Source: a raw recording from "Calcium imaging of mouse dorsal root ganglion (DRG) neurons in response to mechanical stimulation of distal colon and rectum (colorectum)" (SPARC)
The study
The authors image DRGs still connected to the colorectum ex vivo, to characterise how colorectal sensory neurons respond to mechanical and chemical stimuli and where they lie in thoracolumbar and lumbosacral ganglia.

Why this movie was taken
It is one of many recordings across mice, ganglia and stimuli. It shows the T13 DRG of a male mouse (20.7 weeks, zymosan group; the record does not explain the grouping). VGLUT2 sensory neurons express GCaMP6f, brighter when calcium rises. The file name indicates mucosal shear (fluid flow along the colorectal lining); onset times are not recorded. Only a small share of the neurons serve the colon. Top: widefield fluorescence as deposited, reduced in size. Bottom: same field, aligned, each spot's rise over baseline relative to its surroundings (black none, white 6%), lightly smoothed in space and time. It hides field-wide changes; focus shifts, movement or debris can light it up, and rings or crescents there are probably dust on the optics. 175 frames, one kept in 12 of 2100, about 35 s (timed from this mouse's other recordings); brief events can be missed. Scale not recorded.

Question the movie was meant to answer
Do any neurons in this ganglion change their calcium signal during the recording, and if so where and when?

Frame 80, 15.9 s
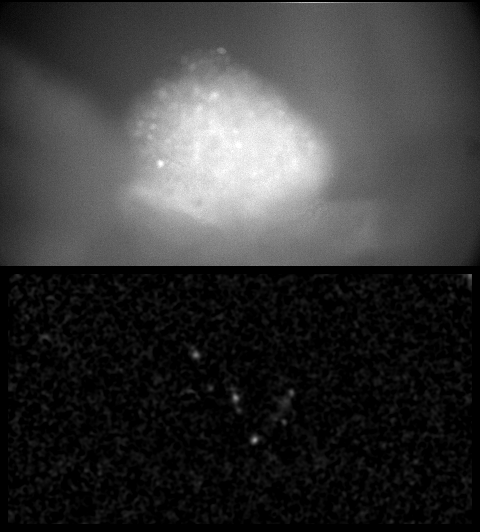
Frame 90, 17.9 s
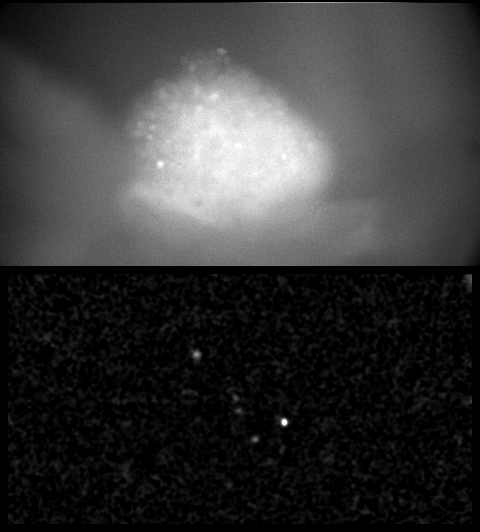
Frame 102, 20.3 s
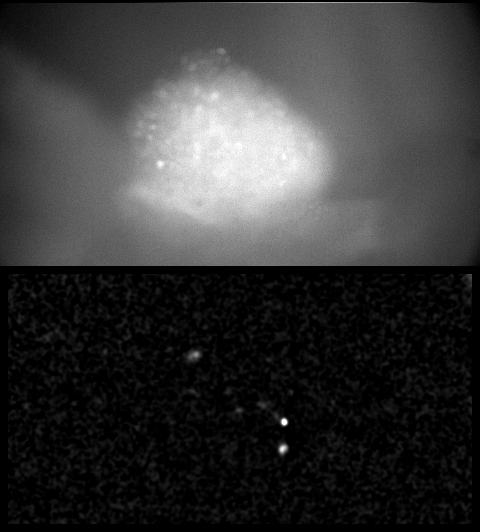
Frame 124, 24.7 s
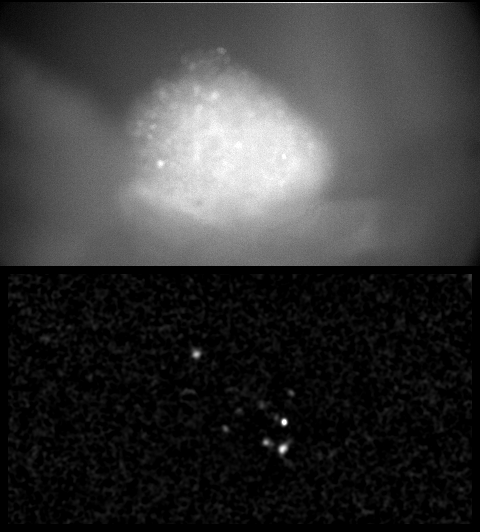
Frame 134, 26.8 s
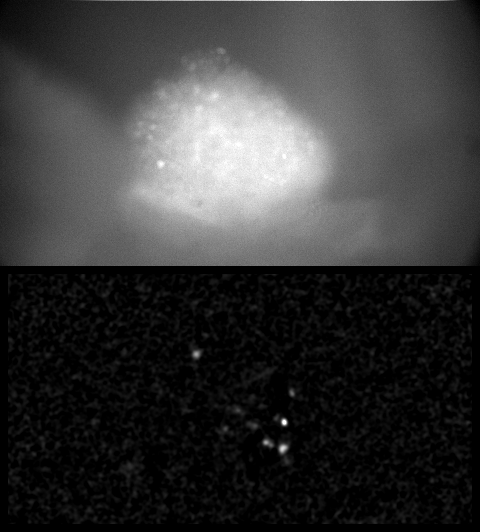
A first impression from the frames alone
A plateau of about 12 s ends in a recovery of about 3 s, so slow passive calcium clearance is a poor explanation. Seen: the GCaMP6f signal of this neuron sits at the display ceiling from about 16.9 to 29 s, then falls to roughly a fifth by about 32.2 s. Inference: if that fall is near exponential, the time constant is about 2 s. Coasting at the ceiling for 12 s after one early burst would then need a peak hundreds of times the 6% ceiling, which is implausible. The neuron therefore probably kept firing until about 29 s and then slowed quickly. Established knowledge offers another route: in DRG somata, mitochondria take up a large calcium load and release it slowly, giving a plateau followed by faster recovery. The earlier notes left slow clearance open; the decay shape narrows it to prolonged firing or a mitochondrial shoulder. Display and raw saturation hide the plateau's real shape.

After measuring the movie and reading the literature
Sensory neuron's long calcium plateau is partly clipping
One neuron in a gut-connected ganglion stayed bright for about 14 seconds, but the camera's brightness limit hid its true shape: the signal began to fall seconds before the display showed it, in a way that one linearly fading burst cannot explain, while the cause (probably continued firing) was not tested.

What is untested comes first: no electrode, nerve block or mitochondrial drug was used, and the decoded file holds one frame in 12, so the cause of this neuron's plateau is inferred. What follows concerns one neuron in one recording.

A small neuron near the tapered tip of this T13 ganglion brightens for about 14 s (half-width). The event is genuine: the spot rises about 10% over its ring while the ring stays flat, nearby texture keeps 94-98% of its contrast, and neighbours change at other times.

Its described shape needs correcting. Acquisition is 8-bit and the ganglion already glows near 234 of 255, so 10-17 pixels of this cell sit at the limit from about 17 to 28 s. The flat 12 s is partly clipping, in the raw panel and hence in the derived one. Edge pixels below the limit show a plateau from 18 to 24 s and a fall that starts near 25 s, passes half at 28-30 s and ends near 32 s. The fall takes 7-8 s, accelerating, not 3 s. The spot narrows, so the start of the fall is uncertain. Downsizing and averaging do not create this: undoing possible earlier clipping leaves the timing unchanged.

The reader's conclusion partly survives. A single exponential from 18 s is rejected in all 10 variants tested, and simulated bursts that hold the core at the limit would flood the 3-4 px ring with 26-27 levels, where the real ring shows 5. Linear passive clearance is excluded. Saturating-indicator clearance is not: it predicts the sigmoid that fits best, needing calcium perhaps 20-43 times half-saturation, not hundreds. Mitochondria or saturable pumps could also serve; a plateau in decay after more than 50 spikes is published in other DRG neurons.

Prolonged firing stays the plainest account, at about 65%. GCaMP6f here recovers in 1-2 s after a spike and sums above 0.5 Hz, and the rise is slow and stepped. Long events are a minority: 8 of 42 complete events in four recordings of this ganglion reach 10 s, and 6 of those 8 are clipped. The 2 unclipped ones also fall non-exponentially. No convincing long event appeared in two other mice.

Paired displacements near 5 and 26-27 s in 4 of 4 shear and 0 of 2 distension movies probably mark flow, but neurons are mixed around them, so no stimulus link is established.

The nearest paper, PMC6513768, already shows repeated spikes fusing into a raised signal. What remains is a caution: read bright cells here from unclipped edge pixels. Low interest as biology.

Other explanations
1. Indicator saturation with passive clearance after a short bout, about 15%. Exponentially falling calcium read through a cooperative indicator gives this sigmoid, the best-fitting form. With Hill 2.3 (established knowledge) it needs calcium 20-43 times the half-saturation point at 18 s (154 times with free width; about 9 times from the a check fit, my calculation). 'Hundreds of times' therefore holds only for a linear indicator. Against: slow stepped rise and published recovery of 1-2 s.
2. Mitochondrial shoulder or saturable pumps, about 15%. A plateau during decay after more than 50 spikes is reported in parvalbumin DRG neurons (PMC6709205). Shape cannot separate this from firing. Against: no peak above the plateau in the edge pixels; it still needs a heavy initial load.
3. Focus or movement, about 3%. Against: texture keeps 94-98% of contrast and neighbours change at other times. For: slow drift and narrowing of the spot.
4. Linear exponential coasting above the ceiling, under 2%. Against: edge pixels, fits and simulations.

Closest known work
Nearest: PMC6513768 (opened, passages): same laboratory, lumbosacral DRG, GCaMP6f with simultaneous intracellular recording; recovery 1-2 s, summation above 0.5 Hz, spikes unresolved at 8 Hz but the raised level reflects rate. Differs: electrically driven in the validation. Left as new: only the clipping caution for this recording.
PMC7991386 (opened): same preparation, indicator and stimulus; fusion of transients with repeated spikes. Differs: no named long plateau, no clipping analysis in the passages read.
PMC6709205 (opened, passages): GCaMP6s in parvalbumin DRG neurons; trains of more than 50 spikes give 'a plateau during the decay phase'; reviews pumps and mitochondria. Differs: other cell class, slower indicator, known input.
PMC11017743 (opened, passages): in vivo GCaMP6s; lidocaine on the nerve silences ongoing DRG calcium activity; notes GCaMP6 saturates near 0.5 Hz. Differs: slower indicator, paw/joint inflammation.
Classic mitochondrial-shoulder papers in DRG were not found in three searches; that mechanism is general knowledge.

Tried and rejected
Focus change at 29 s (texture gain steady). Field-wide brightness change (means nearly flat). Lyr1 and Lyr2 as simultaneous views: motion correlates at 0.5-0.6 for the shear pair but cell activity mostly does not match, so not used as a replicate. Spike ripple (none above noise; not a meaningful negative). Single exponential decay. Clipping before downsizing as the cause of the edge shape: inverting it for noise 4-23 leaves the timing unchanged, and pixel noise does not shrink near 240 (sd 4.8, neighbour correlation 0.01). Attribution to flow offset: other neurons are mixed.

